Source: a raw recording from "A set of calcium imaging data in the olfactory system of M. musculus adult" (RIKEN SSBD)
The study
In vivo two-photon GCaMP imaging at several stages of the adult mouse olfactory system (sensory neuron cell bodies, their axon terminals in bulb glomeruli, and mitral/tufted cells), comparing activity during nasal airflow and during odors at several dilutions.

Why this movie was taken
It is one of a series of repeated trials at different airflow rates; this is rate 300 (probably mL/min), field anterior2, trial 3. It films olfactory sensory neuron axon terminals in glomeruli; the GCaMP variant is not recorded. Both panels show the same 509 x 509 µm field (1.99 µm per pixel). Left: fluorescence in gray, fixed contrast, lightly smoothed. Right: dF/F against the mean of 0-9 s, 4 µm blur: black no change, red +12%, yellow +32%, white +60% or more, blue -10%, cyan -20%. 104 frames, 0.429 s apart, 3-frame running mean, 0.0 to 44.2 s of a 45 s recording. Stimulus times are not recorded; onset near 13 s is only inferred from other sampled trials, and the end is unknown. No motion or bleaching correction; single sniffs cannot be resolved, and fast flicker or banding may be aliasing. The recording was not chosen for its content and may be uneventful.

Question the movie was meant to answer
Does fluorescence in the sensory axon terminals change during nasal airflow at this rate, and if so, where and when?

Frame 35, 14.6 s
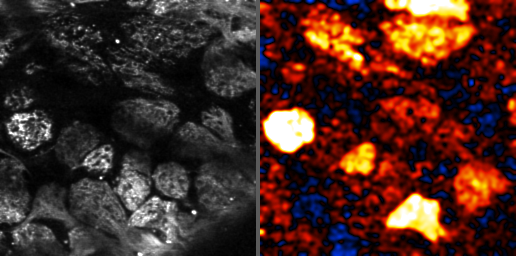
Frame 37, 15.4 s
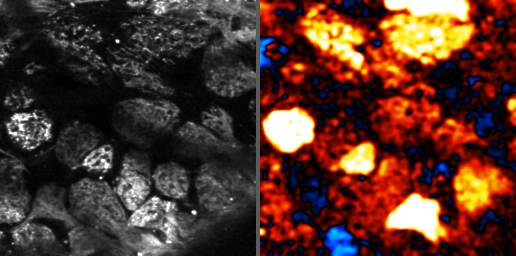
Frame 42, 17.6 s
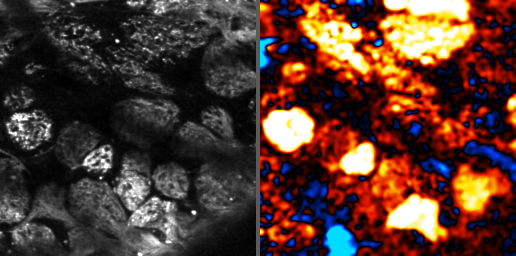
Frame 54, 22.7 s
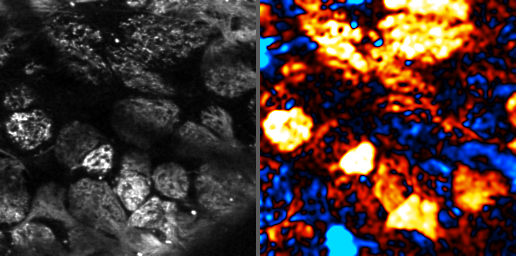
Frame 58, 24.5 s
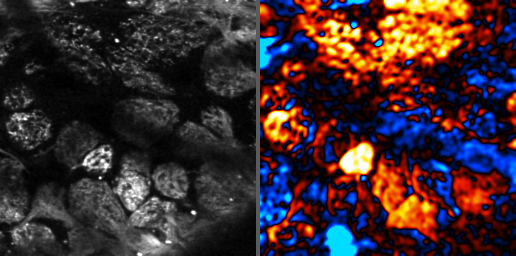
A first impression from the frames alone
A whole glomerulus loses about half its resting fluorescence during airflow. Seen: the dip appears by about 14.6 s, fills the outline evenly, passes the map's -20% floor, reaches about -48% near 23 s, starts reversing as the responders collapse near 24 s, and is at baseline by about 31.5 s. It begins before the tissue has moved appreciably. Inference: calcium falls below a substantial resting level. This needs tonic firing or high resting calcium in these axons, which airflow then reduces, either in the nose (inverse agonism, removal of an ambient odor by the air stream, less breath-driven input) or by presynaptic inhibition. Removal of an ambient ligand by flowing clean air would give both the slow deepening and the slow return. The summary says it recurs in all other trials examined.

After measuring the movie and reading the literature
One smell-nerve cluster dims during nasal airflow
During nasal airflow, one cluster of smell-nerve endings in one mouse brain field reversibly lost between a fifth and a half of its resting calcium-sensor glow in six of six trials, while many of its neighbours brightened or stayed nearly level; the cause is not known.

What could not be tested comes first: there is no calcium-insensitive marker, z-stack, no-airflow trial, cell-body recording or receptor blocker here. The cause is therefore untested, and a focus contribution cannot be removed.

Sensory axons of one receptor type gather in a glomerulus, and GCaMP reports their calcium. During airflow many glomeruli in this field brighten. One, cut by the lower edge, dims instead: visibly, to -49% at 23 s, back to baseline near 31.5 s, and within about 4 pixels of its outline. It dims in 6 of 6 trials: -35, -49 and -54% at rate 300, -34% at 200, -21.5% twice at 50. Compared with 330-348 equal-sized patches per trial, none falls as far in any trial; the next lowest reach -9.5 to -19%. These are six repeats of one glomerulus, not six cases.

The reader's statement that it precedes tissue movement holds only for sideways motion. Focus changes too. In the main movie nearby texture drops from r 0.99 to 0.94, and a bright spot beside the glomerulus dims 30-38% during much of the dip. Even at rate 50 that spot dips 8-15% early, and neighbours fall by up to 7%. 'Half' is not a clean calcium value.

Focus is unlikely to be everything. Late in 200_1 the spot is back within 5% of baseline while the glomerulus is still down 24-35%; both rate-50 trials show similar separations. Trials in planes that differ more than the within-trial change (texture r 0.82) share the same resting brightness, 0.240 and 0.241, and across six baselines spot and glomerulus brightness are unrelated. This assumes equal resting calcium. I put a real calcium decrease at about 0.82, with a secure size of 15-20%.

Movie averaging, smoothing and gamma cannot produce a 20-second loss confined to one outline (inference).

A fall below rest needs a raised resting level, which published work makes plausible (PMC13116878). Washed-out ambient ligand, lost breath-driven input and presynaptic inhibition all fit; nothing here separates them.

The nearest opened paper, PMC6768483, reports negative responses of lateral, and mild suppression of dorsal, sensory glomeruli to air pressure changes; PMC7335155 notes odor-evoked inhibitory responses in sensory glomeruli. What remains new is one glomerulus with a sustained, repeatable fall below rest during airflow. The likely source paper (Iwata 2017) and the group's 2020 inhibition paper were not readable, so they may already show it. This is a solid new example of a known kind, with its size overstated at high flow.

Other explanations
1. Focus (z) change alone, about 0.12. For: focus does change, tracks the dip at rate 300 and appears early at rate 50. Against: spot and core dissociate in 200_1, 50_1 and 50_2; between-trial plane differences do not dim this glomerulus; no other patch falls as far.

2. Sideways drift at the clipped lower border, <0.02: residual local shift <=0.12 px, core excludes y>=248.

3. Vessel dilation absorbing light, about 0.04: shallow bands dim about 11% on the right, but a 20-50% loss bounded by one glomerulus is not expected (inference).

4. Processing: 3-frame averaging, light smoothing, 8-bit gamma and movie compression blur time and edges but cannot create a 20-s, 20-50% loss in one outline (inference). The clipped colour map was not used. Offset is small (floor about 0.004 against 0.23). Bleaching and splicing do not fit full recovery in 6 of 6.

5. pH or other quenching of GCaMP: about 0.03, not testable.

6. Ligand removal versus lost breath/mechanical drive: not separable; the slow time course does not favour ligand wash-out, since calcium and indicator decay are also slow.

7. Presynaptic inhibition: core half-fall lags responders' half-rise by 1.2-3 s. Such inhibition is cited as largely intraglomerular, which counts somewhat against it because this glomerulus does not brighten first reliably.

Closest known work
Nearest opened: PMC6768483 (2019, PLoS Biol, OMP-GCaMP6f; keyword passages). Same: clean air flow/pressure alone, OSN terminals; lateral bulb responds negatively to positive pressure change, dorsal bulb shows 'mild response suppression'. Differs: z-scored responses to air/vacuum balance by camera imaging, not a sustained fall below rest in one glomerulus.

PMC13116878 (2026, Twitch-2B; keyword passages). Same: resting activity is glomerulus-specific, depends on nasal airflow and slightly on ambient odor, and allows graded decreases. Differs: awake, slow ratio maps; clean air gave no significant group change.

PMC7335155 (Zak 2020, OMP-GCaMP3; keyword passages). Same: inhibitory responses exist in OSN glomeruli, more easily detected than in cell bodies. Differs: odors on a constant carrier flow.

Not opened: Inagaki, Iwata, Iwamoto & Imai 2020 Cell Reports (known from citations; probably closest conceptually), Xu 2020 Science, Wachowiak 2005. PMC5676773 (fly): abstract only.

Left as new: the same single glomerulus showing a sustained, reversible fall below rest during airflow at three rates, by two-photon imaging, in 6 of 6 trials, unless the unread source papers show it.

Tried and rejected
- Registration, whole-frame and local: dip unchanged.
- Bright spots with a full background ring were contaminated by the glomerulus; repeated with one-sided background. In the first version, far spots also dimmed in some trials (e.g. -24% in 300_3 and -17% in 300_4 at y 41, x 117; -27% in 200_1 at y 212, x 194), which confirms focus change.
- My first summary used only the 21-24 s window for the rate-50 spot (-3 to -5%); the full time course shows an earlier 8-15% dip, now reported.
- Small rise before the dip (+4 to +6.6% at about 13.7 s in 3 of 6 trials): absent in 300_3 and 300_4, and a neighbour rose equally in 300_1; not claimed.
- Left-edge patch as a second suppressed glomerulus: repeats on the fine map, but in equal-sized patches it is only -18% at most; not claimed.
- Rate dependence: suggestive only.
- Xu 2020, Inagaki protocol and Wachowiak 2005 could not be read.

